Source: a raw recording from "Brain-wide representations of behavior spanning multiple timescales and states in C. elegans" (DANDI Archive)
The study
The authors record neurons across the head of freely crawling adult worms together with locomotion and feeding, and ask how neurons represent behaviour, over which timescales, and how this depends on the animal's state.

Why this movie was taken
It is one of many recordings, not chosen for what it shows; this is a baseline animal with no stimulus (young adult, NeuroPAL strain SWF702). Spots are neuronal nuclei, not identified. Left: GCaMP as recorded (brighter when calcium rises), turning with the head. Top right: GCaMP centred and rotated to hold the head roughly still. Bottom right: calcium-insensitive red nuclear markers, aligned alike; changes shared with this panel are motion or focus. Spinning-disk confocal, maximum projection over depth, so overlapping nuclei merge; fast movement smears nuclei. 100 volumes, about 0.6 s apart, 0 to 59.54 s, from a recording of about 16 min. Pixels 0.36 µm. Contrast is fixed; the view may be rotated or mirrored; bleaching is uncorrected. The stage tracks the head, so travel is not visible. Separately recorded behaviour: forward at about 0.11 mm/s, then a reversal from 14.4 s to the end at about 0.1 mm/s; occasional pumping (0.2 to 0.3 per s) at about 24 to 48 s, otherwise none.

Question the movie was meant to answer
Does GCaMP brightness of any head nuclei change over the minute, independently of the red channel, and does any change relate in time to the recorded locomotion or feeding?

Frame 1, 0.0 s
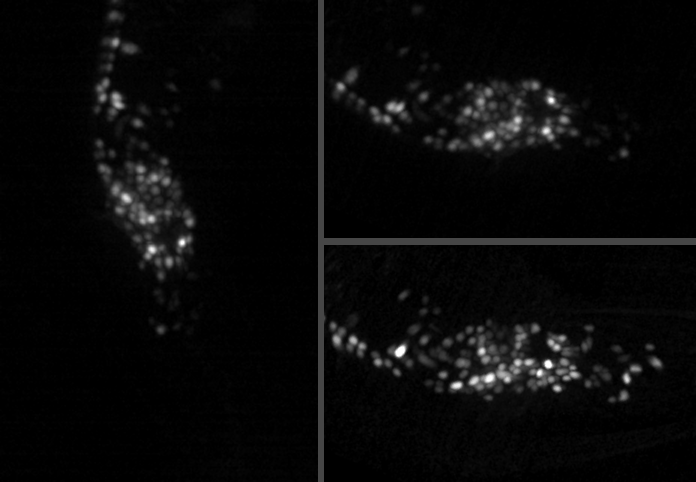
The system is the head nervous system of a crawling adult worm, seen through its neuronal nuclei. The dense mass holds the head ganglia around the nerve ring, where sensory neurons, interneurons and motor neurons exchange signals. The sparser nuclei beyond it lie toward the nose, and the chain trailing the other way probably marks the retrovesicular ganglion and ventral cord. The nucleus-poor gap toward the front of the mass is probably neuropil, which a nuclear signal leaves dark.

When a neuron depolarises, calcium enters and reaches the nucleus, so GCaMP reports activity smoothed over about a second or more. In other recordings, AVB and RIB are more active during forward crawling, and AVA, AVE and RIM during reversals. The recording tests whether such a shift accompanies the reversal at 14.4 s, or whether any cells follow the later pumping.

The animal is now crawling forward without pumping. GCaMP is uneven: a few nuclei at the front of the ganglia stand out, including one on the side opposite the cord that is only moderate in the red channel, while several nose nuclei are bright in red but faint in GCaMP. Expression differs between neurons, so one frame cannot separate high calcium from abundant sensor; only changes over time can.

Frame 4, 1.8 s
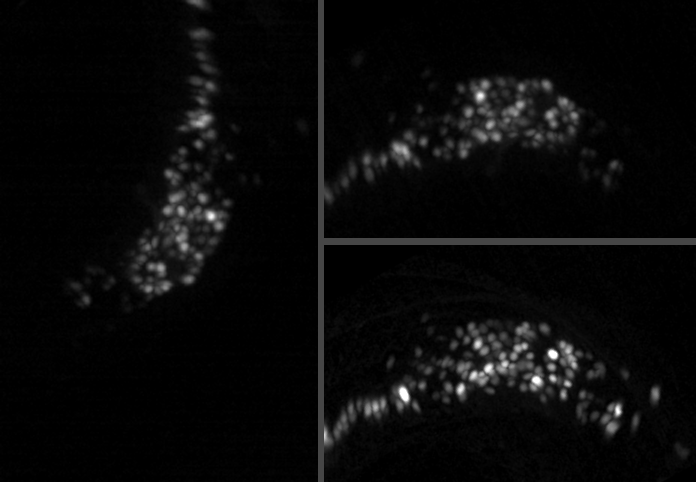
The worm swings its head toward the ventral side, as it does in each undulation of forward crawling. The nose turns first, then the ganglia and neck follow, until the presumed ventral cord lies on the inside of the bend. The cord nuclei crowd together there, as expected if ventral muscle shortens while dorsal muscle relaxes.

During the swing, the two GCaMP-bright nuclei at the front of the ganglia, one dorsal and one ventral, fade; the dorsal one loses about 40%, while the red channel changes much less. A few nuclei in the ventral middle of the mass fade too. A nucleus at the dorsal rear does the opposite: its GCaMP rises by about 70% to become the brightest, with little red change. Calcium has therefore probably fallen in the front cells and risen in the rear one.

The front cells could be head motor neurons that follow bending, such as RME or SMD. RMED, on the dorsal side, is known to rise with dorsal bends and RMEV with ventral ones (PMC4854516), so a joint fall fits that pair poorly. A slower change affecting several cells is the alternative; only later bends can separate the two.

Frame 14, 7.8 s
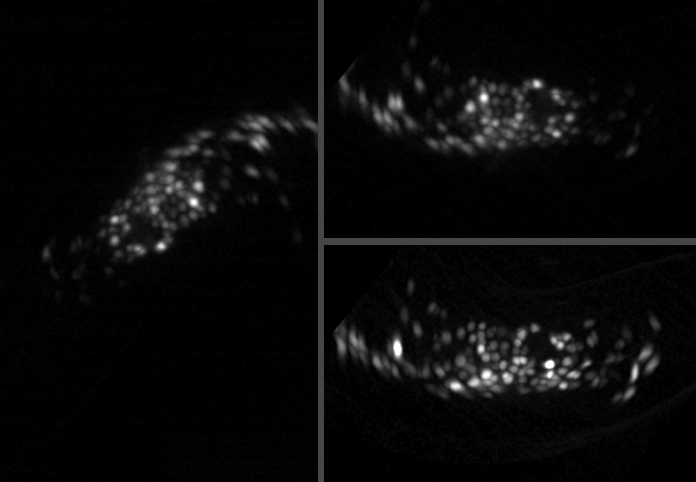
The worm is still crawling forward, before the recorded reversal, and its head and neck alternate sides: ventral around 2.4 s, dorsal by 4.2 s, ventral again around 6 s, dorsal by 7.2 to 7.8 s. One cycle therefore takes nearly 4 s. By 7.8 s the neck bends dorsally with the cord on the outside, presumably because dorsal muscle contracts while ventral muscle relaxes.

A second dorsal neuron, at the dorsal apex of the ganglia just behind the presumed neuropil, brightens from about 3 s and by 4.8 s is among the brightest cells, nearly three times its starting GCaMP with steady red, so its calcium rises. It lies behind the dorsal front neuron, which stays dim throughout. The apex cell remains bright through the ventral swing at 6.0 s, so it does not simply follow each bend. The ventral front neuron partly recovers from about 4 s.

The dorsal rear neuron finishes its rise by 3.0 s and stays bright through both bend directions, and a neighbour just behind it brightens over the same seconds. Because these cells rose first, their brightness is sustained activity rather than abundant sensor.

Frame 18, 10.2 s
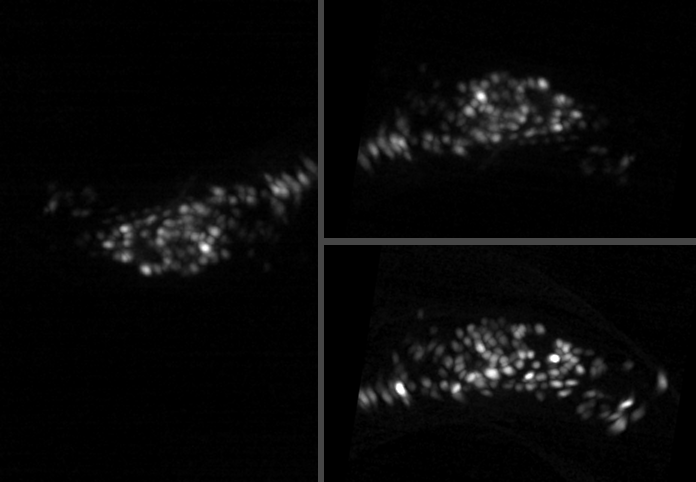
The worm continues forward crawling by passing a new ventral bend from its nose back along the neck. The nose already points ventrally at 8.4 s while the neck still curves dorsally; the neck straightens by 9.0 s, and by 10.2 s the cord lies inside the bend. This head-to-tail order fits forward crawling, in which other work shows that motor neurons sensing the bend ahead help carry it backward. Successive ventral bends are 3 to 4 s apart.

The dorsal apex neuron stays bright through most of this swing and dims only slightly by 10.2 s, so its calcium does not follow each bend. The dorsal rear neuron remains brightest without a matching red signal, and the neighbour behind it also stays raised. The dorsal front neuron is still well below its level at the start. Nothing yet clearly foreshadows the reversal.

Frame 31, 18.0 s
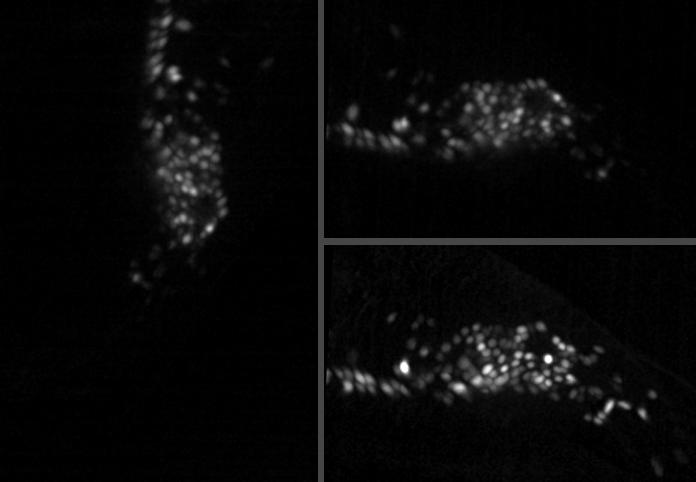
The worm switches from forward crawling to reversal, and its head neurons change activity at the same time. The dorsal rear neuron, brightest in GCaMP through 13.8 s, begins to dim at 14.4 s, has lost about half its signal by 15.6 s and keeps falling to 18.0 s, while its red counterpart stays distinct at 15.0 and 18.0 s. The neighbour behind it falls as well. The dorsal apex neuron, already declining slowly during forward crawling, drops further. Calcium has therefore fallen in several cells together. Forward-active neurons such as AVB or RIB would be expected to behave this way (PMC8570696), but the cells are unidentified and this is one transition.

The dorsal front neuron, just anterior to the apex cell and dim during most of the forward run, nearly doubles in GCaMP between 13.8 and 15.6 s with steady red. It remains prominent at 18.0 s, though below its peak. It probably gains calcium with the reversal, although ventral bending of the nose offers another explanation.

Rapid head movement smears both channels at 14.4 s, but the sharp frames at 13.8 and 15.0 s place the start of both changes within about 0.6 s of the reversal.

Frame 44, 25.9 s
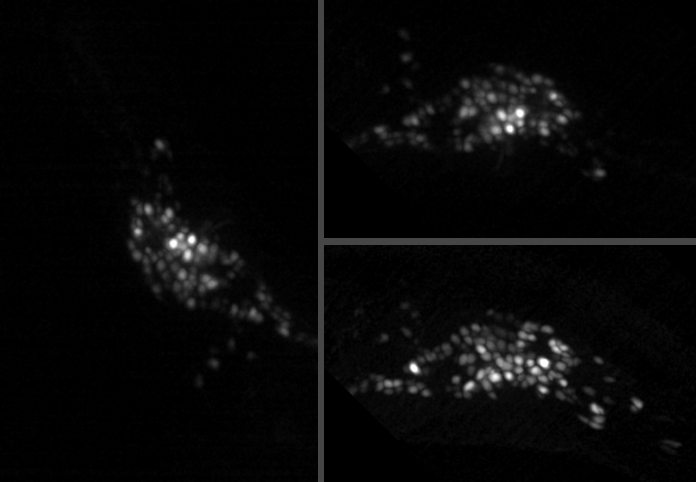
A small group of neurons in the ventral middle of the head ganglia gains calcium while the worm keeps reversing. Its nuclei creep up in GCaMP from about 18 s, steepen between 20.4 and 22.9 s and are the brightest cells by 25.9 s, at roughly four times their level near reversal onset, while their red counterparts stay moderate. They remain bright as the neck swings from ventral to dorsal and back, so neither bending nor overlap explains the rise easily. The dorsal bends at about 18.6 and 24 s begin at the neck while the nose still points ventrally, as expected of a backward-driving wave.

Reversal neurons such as AVA, AVE or RIM are possible, but those usually rise near reversal onset, and this rise starts about 3 s later and takes several more to build. It begins well before the recorded pumping at about 24 s, so feeding did not start it. Bilateral partners could account for adjacent nuclei, but that is a guess.

The dorsal front neuron peaks near 20.4 s and fluctuates to a dimmer level by 25.9 s despite continued reversal, so it does not simply track backward movement. One nucleus near the nose tip also brightens by half or more without a red rise. The dorsal rear neuron has not regained its prominence, consistent with forward-associated activity.

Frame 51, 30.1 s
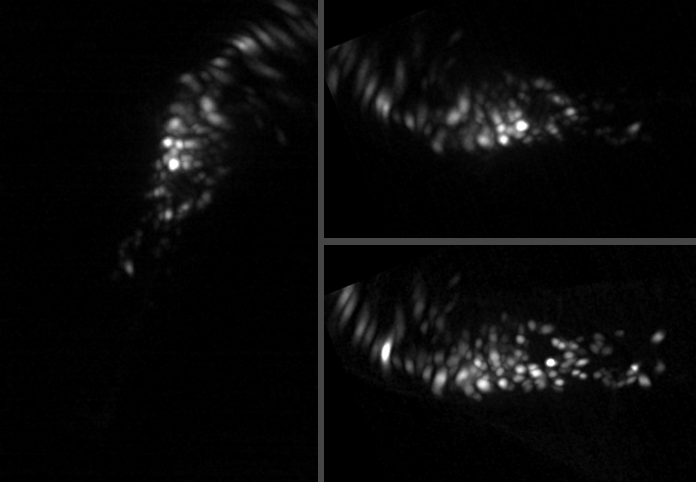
The worm keeps reversing, and its bend again travels toward the nose. Around 27.7 s the neck and nose both curve ventrally. By 28.9 s the neck has straightened while the nose is still curled, and by 30.1 s the neck bends dorsally while the front of the head is nearly straight. This neck-before-nose order is opposite to that at 10.2 s, fitting a backward-driving motor pattern. The head's heading also swings dorsally by well over 90°, probably as the body draws it back around a deep ventral curve.

The ventral middle neurons stay among the brightest in GCaMP through both bend directions, without an equal red rise, so their raised calcium now looks sustained. That argues further against bend coding and favours a slower state or a sustained reversal-related signal. Sparse pumping overlaps this period, but no pulse-like changes stand out, so a feeding link remains unproven.

A neuron at the rear of the ganglia, ventral to the dorsal rear cell, brightens from about 27.7 s with only a small red change, so activity may be spreading to another cell late in the reversal. The dorsal front neuron brightens around 27.1 s with the ventral nose bend and is dim by 30.1 s; the dorsal rear neuron shows no clear recovery.

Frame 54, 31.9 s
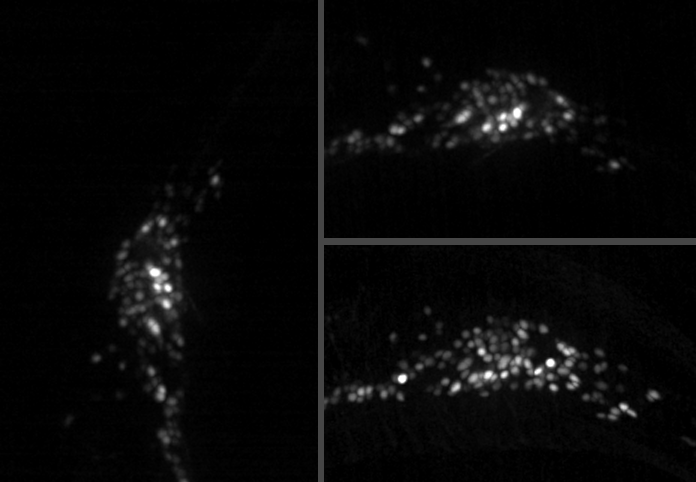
The worm sweeps its head through roughly 160° toward the ventral side in under 2 s, as the neck changes from a dorsal to a ventral bend. Backing around a dorsal bend should itself turn the head ventrally, but at about 0.1 mm/s this rate would need a bend radius of only about 0.06 mm, so active ventral muscle contraction in the head and neck may add to the body's pull. At 31.3 s the nose tips slightly ventrally while the neck is still slightly dorsal, and both arch ventrally by 31.9 s. Nose and neck therefore change almost together, without the clear neck lead of the previous dorsal bend.

The ventral middle neurons remain brightest in GCaMP through this sweep, about 10 s after they rose. As the head slows, they resolve into about four nuclei, with moderate to fairly bright red counterparts; sharper separation, rather than recruitment, probably explains the larger count. Their persistence supports a slower state or sustained reversal-related signal over bend coding. The rear neuron also stays raised. The dorsal front neuron about doubles again as the nose tips ventrally, with little red change.

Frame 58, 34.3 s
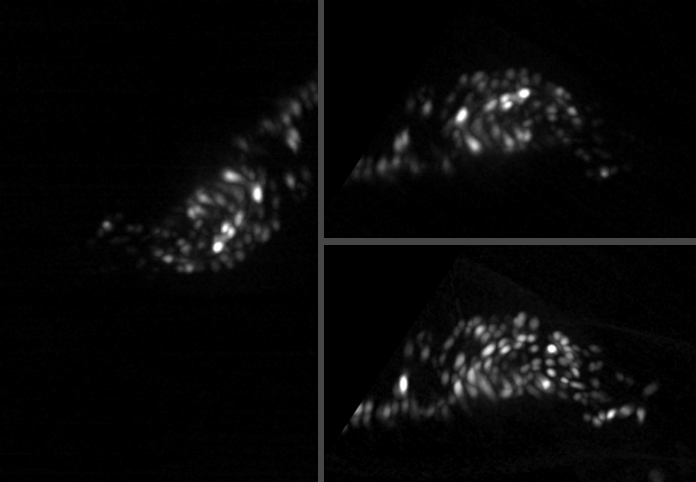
The worm keeps backing around a ventral bend, and its heading turns nearly 130° toward the dorsal side between 31.9 and 34.3 s, although head and neck stay curved ventrally. Reversing along a ventral curve should produce this rotation; at 0.1 mm/s it implies a bend radius near 0.1 mm, tight but plausible.

The ventral middle neurons remain bright in GCaMP, with the front one most prominent at 34.3 s, more than 12 s after they rose. Behind them, the rear neuron that had brightened by about 28 s becomes comparably bright from 32.5 s. It is not the dorsal rear neuron of the forward run, whose own place in the red pattern stays dim. Its calcium is probably raised, but its red signal also grows during this deep ventral bend, so overlap or a changed viewing angle explains much of the further increase, and rotational smear affects both channels by 34.3 s.

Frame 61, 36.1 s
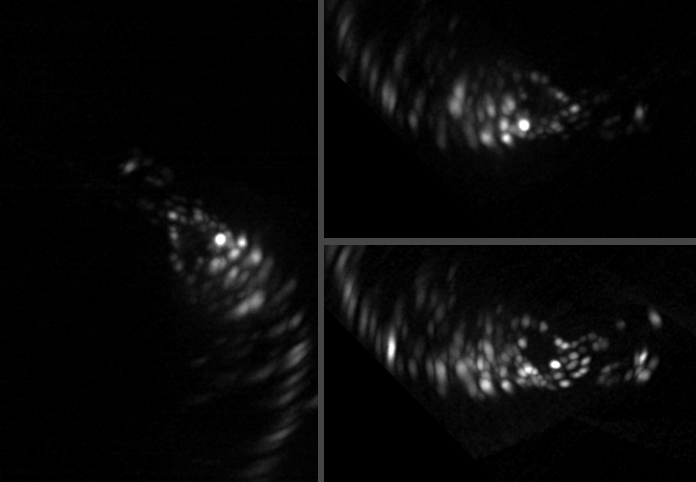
The worm keeps reversing and exchanges its ventral bend for a dorsal one, beginning at the neck. At 34.9 s the neck already curves dorsally while the nose still points ventrally; head and neck are nearly straight at 35.5 s and bend dorsally by 36.1 s. This repeats the neck-before-nose order at 30.1 s, as expected of a backward-driving wave. Between 34.9 and 36.1 s the heading swings nearly 100° ventrally, as backing around a dorsal bend should make it do, supporting the geometric explanation.

The ventral middle neurons stay bright through this bend reversal, the front one strongest, now about 14 s after they rose, so their calcium again looks sustained. Their rear members look weaker at 36.1 s, but the neck moves fastest and smears both channels there, so I would not infer falling calcium.

The bright rear neuron separates into two adjacent nuclei at 34.9 s, confirming that overlap contributed to its brightness during the ventral bend. The dorsal front neuron is dim again now that the nose has lost its ventral bend.

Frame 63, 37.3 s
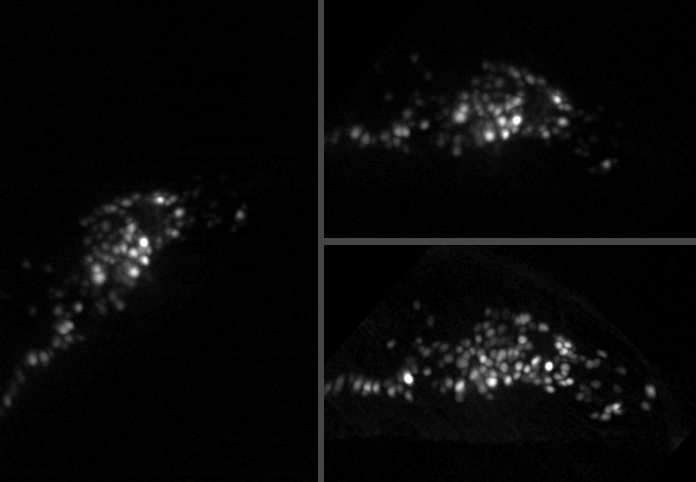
The worm swings its head further ventrally as the dorsal bend unwinds and a new ventral bend forms at the front. The nose tips slightly ventrally at 36.7 s while the neck still curves dorsally; by 37.3 s the neck has nearly straightened and the front of the head arches ventrally. The nose therefore looks ahead of the neck by at most one volume, unlike the clear neck lead when dorsal bends formed. This nose carries a ventral set for most of the recording, so it needs little change to point ventrally, and an independent head flexion is possible but not shown. The heading rotates about 90° in 1.2 s; backing at 0.1 mm/s alone would require a bend radius of about 0.07 mm, so active ventral muscle contraction may contribute.

The ventral middle neurons still stand out in GCaMP about 15 s after rising. Their rear members are bright again once sharp, confirming that smear explained their weakness at 36.1 s. The front one stays close to the top of the displayed range, with no fall that can be read. The dorsal front neuron more than doubles by 37.3 s as the nose tips ventrally, with little red change, as it did in earlier ventral bends. The rear pair remains visible without a clear change.

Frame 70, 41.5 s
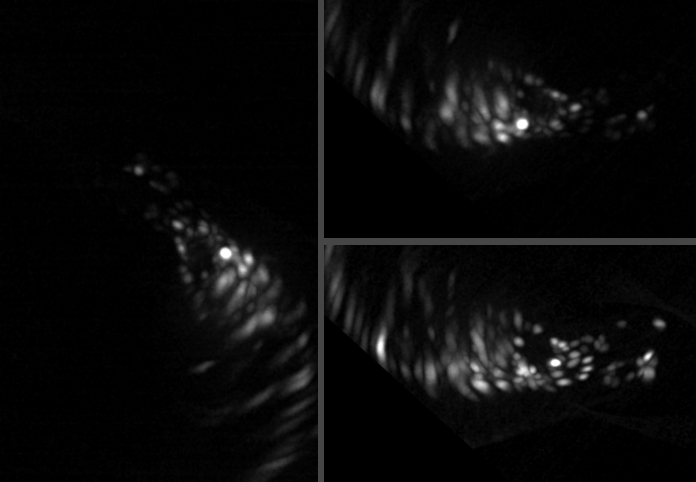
The worm keeps backing around a deepening ventral bend, then begins a dorsal one at the neck. Its heading turns roughly 130° dorsally between 37.9 and 40.3 s, as backing along a ventral curve should produce. The head and neck then nearly straighten, and by 41.5 s the neck arches dorsally while the front of the head stays almost straight. Another neck-first change supports a backward-driving wave.

The front ventral middle neuron is clearly the brightest cell at 39.7 to 41.5 s, while red nuclei there stay moderate. It has sat at the ceiling of the displayed range for about 10 s, so a further rise cannot be told from a held plateau. Its elongated outline around 40.3 to 40.9 s suggests that an overlapping nucleus may add to it. Its neighbours remain bright.

The group has now stayed bright for about 20 s, favouring sustained reversal-related or state activity; sparse pumping continues without an evident match. The dorsal front neuron, prominent at 37.9 s, loses more than half its GCaMP by 40.3 s as the nose straightens, with a smaller red change. Having risen and fallen with several successive nose bends, it probably carries a bend-related signal during reversal.

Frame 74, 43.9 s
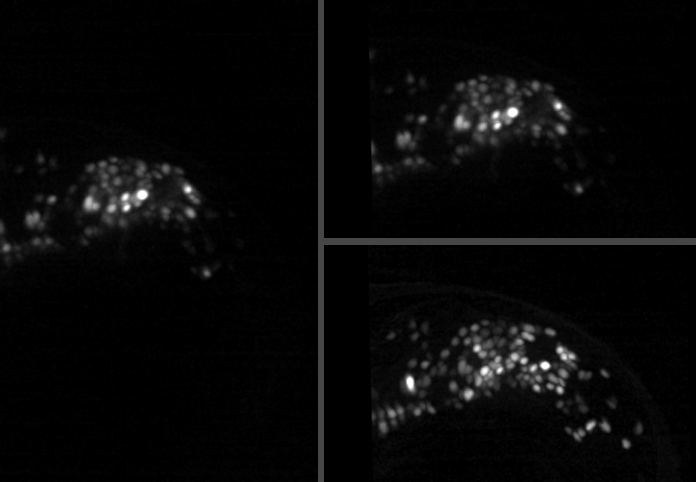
The worm keeps reversing, replaces its dorsal bend with a ventral one, and swings its heading ventrally by roughly 120° between 41.5 and 42.7 s. At 42.1 s the neck is still dorsal; by 42.7 s it is nearly straight while the nose tips ventrally, and by 43.9 s the nose curls strongly and the neck arches ventrally too. As at 37.3 s, nose and neck turn ventral almost together with the nose slightly ahead to the eye, whereas dorsal bends have clearly begun at the neck. The head may add its own ventral flexion to the backward wave, since backing at 0.1 mm/s seems slow for the whole rotation, but the nose's standing ventral set could give the same impression.

The front ventral middle neuron stays brightest in GCaMP, with bright companions behind it, about 22 s after the rise, so their raised calcium has outlasted another bend change. The dorsal front neuron brightens again, to nearly three times its level at 42.7 s by 43.9 s, with only a slight red rise. It has now done this in successive ventral nose bends of the reversal, which favours bend-related calcium, though overlap remains possible.

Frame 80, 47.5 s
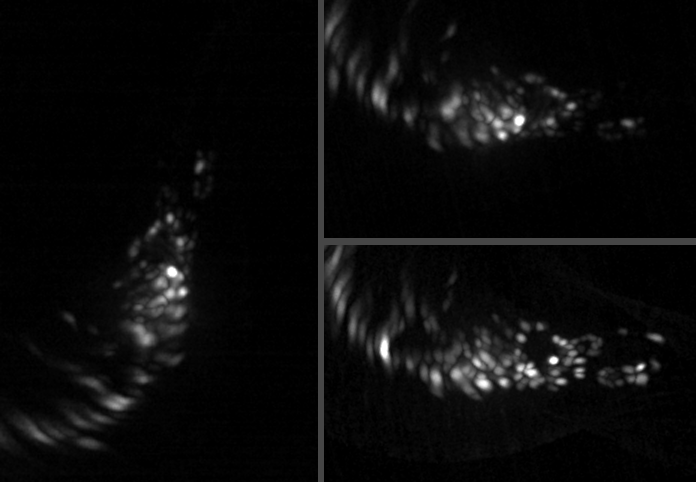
The worm keeps backing around its ventral bend, then starts a dorsal bend at the neck. Its heading turns roughly 120° dorsally by 46.9 s, as backing along a ventral curve should produce. The neck straightens by about 45.7 s while the nose is still curled ventrally. It arches dorsally by 46.9 s and deeply by 47.5 s, when the nose has nearly straightened and the heading has begun to swing back. The neck has led in the dorsal bends so far, strengthening the case for a backward-driving wave.

The dorsal front neuron stays bright in GCaMP through 45.7 s, then fades as the ventral nose bend unwinds, while nearby red nuclei remain distinct. It outlasts the neck's ventral bend, so it follows the nose more closely than the neck. Having repeated over several reversal bends, this favours calcium linked to ventral bending, though overlap and identity remain uncertain.

The front ventral middle neuron remains brightest about 26 s after the group rose, through another full change of bend, so its activity still looks sustained. Its companions appear weaker at 47.5 s, but fast neck motion smears both channels there.

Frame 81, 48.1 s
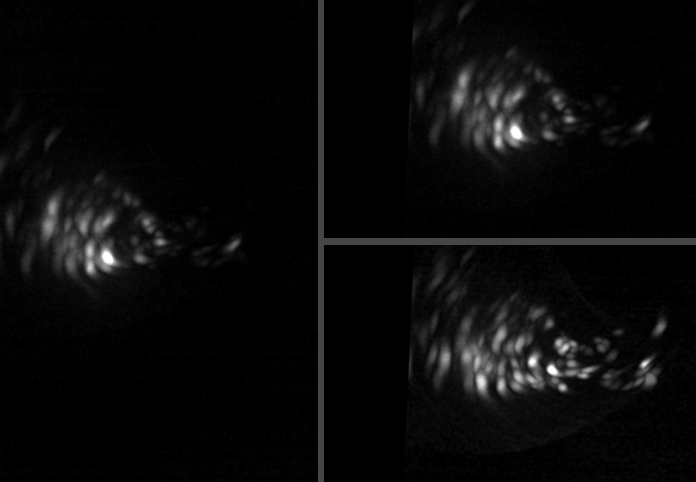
The worm keeps reversing while its neck holds a dorsal bend, and its heading swings ventrally by roughly 80° in a single 0.6 s step. Backing around a dorsal bend should turn the head this way. At 0.1 mm/s, however, this turn would need a bend radius of only about 0.04 mm, so partial unwinding of the neck bend, perhaps with ventral muscle contracting, probably contributes. The nose shows no clear ventral tip yet, unlike at 37.3 and 42.7 s, so a new head-first ventral bend has not visibly begun.

The front ventral middle neuron remains much the brightest in GCaMP, about 26 s after the group rose, and two companions stay bright behind it although rotation smears both channels; red nuclei there are moderate. Their calcium therefore still looks sustained, with no visible drop as the recorded pumping ends near 48 s, although a slower decline could only appear later. The dorsal front neuron does not stand out, which fits its link to ventral bending.

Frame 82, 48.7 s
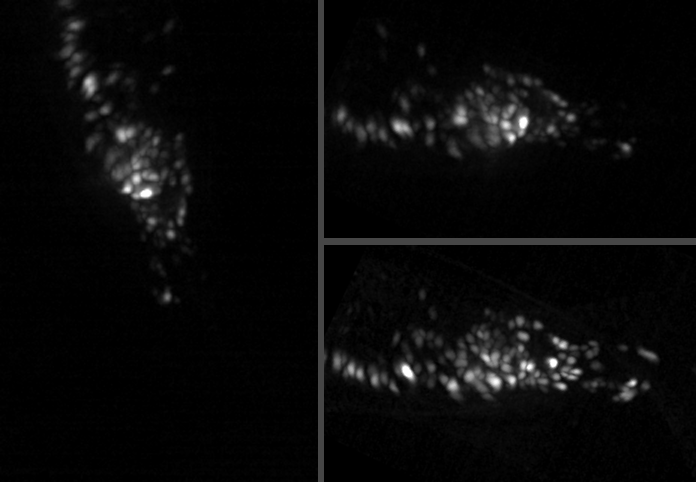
The worm unwinds its dorsal neck bend while reversing and begins a slight ventral flexion at the front. Its heading swings ventrally by about another 70° in 0.6 s, and by 48.7 s the cord and ganglia are nearly straight while the nose tips slightly ventrally. The missing ventral tip at 48.1 s has therefore now appeared, as at 37.3 and 42.7 s. Relaxing dorsal muscle and shortening ventral muscle in the head and neck probably contribute, because backing at 0.1 mm/s alone would again need a very tight bend.

The slower rotation separates the ventral middle neurons: the front one remains brightest in GCaMP, with two or more bright companions behind it and no matching red prominence. Smear therefore probably explains the companions' weakness at 47.5 s. The group's calcium still looks raised about 27 s after it rose, with no drop just after recorded pumping ends. The dorsal front neuron does not stand out yet, although the ventral flexion is still slight. The brightest cord nucleus is equally prominent in red, so it gives no evidence of activity.

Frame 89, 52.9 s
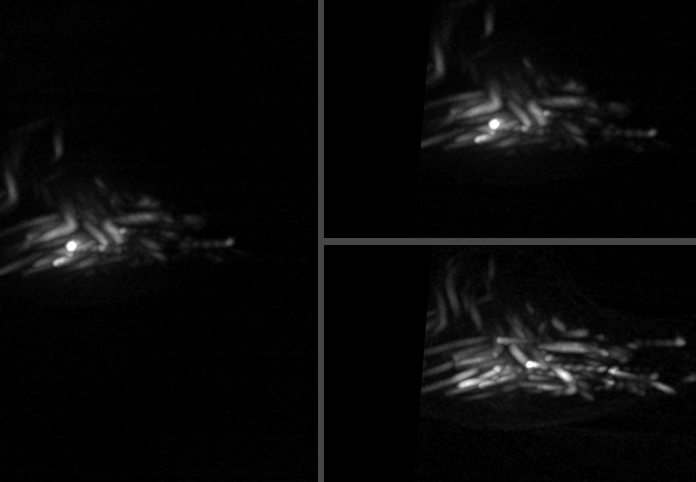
The worm keeps reversing and deepens its ventral bend from nose through neck by 49.9 to 50.5 s. Its heading then turns dorsally, more than 90° by 51.7 s, as backing along a ventral curve should produce. By 51.7 s the neck already curves dorsally while the nose still tips ventrally, and the neck appears sharply dorsal by 52.9 s, another neck-first dorsal bend.

The dorsal front neuron, not prominent at 48.7 s, brightens in GCaMP by 49.3 to 51.1 s and fades by 52.3 s as the bend unwinds, while a bright red nucleus nearby stays steady. This repeat, expected from earlier cycles, strengthens its link to ventral bending during reversal.

The front ventral middle neuron remains brightest about 31 s after the group rose, and its companions stay bright through 52.3 s. With pumping over for nearly 5 s, sustained calcium makes direct dependence on pumping less likely and favours a reversal-related or slower state. At 52.9 s rapid motion streaks most nuclei in both channels, so the others' calcium cannot be compared.

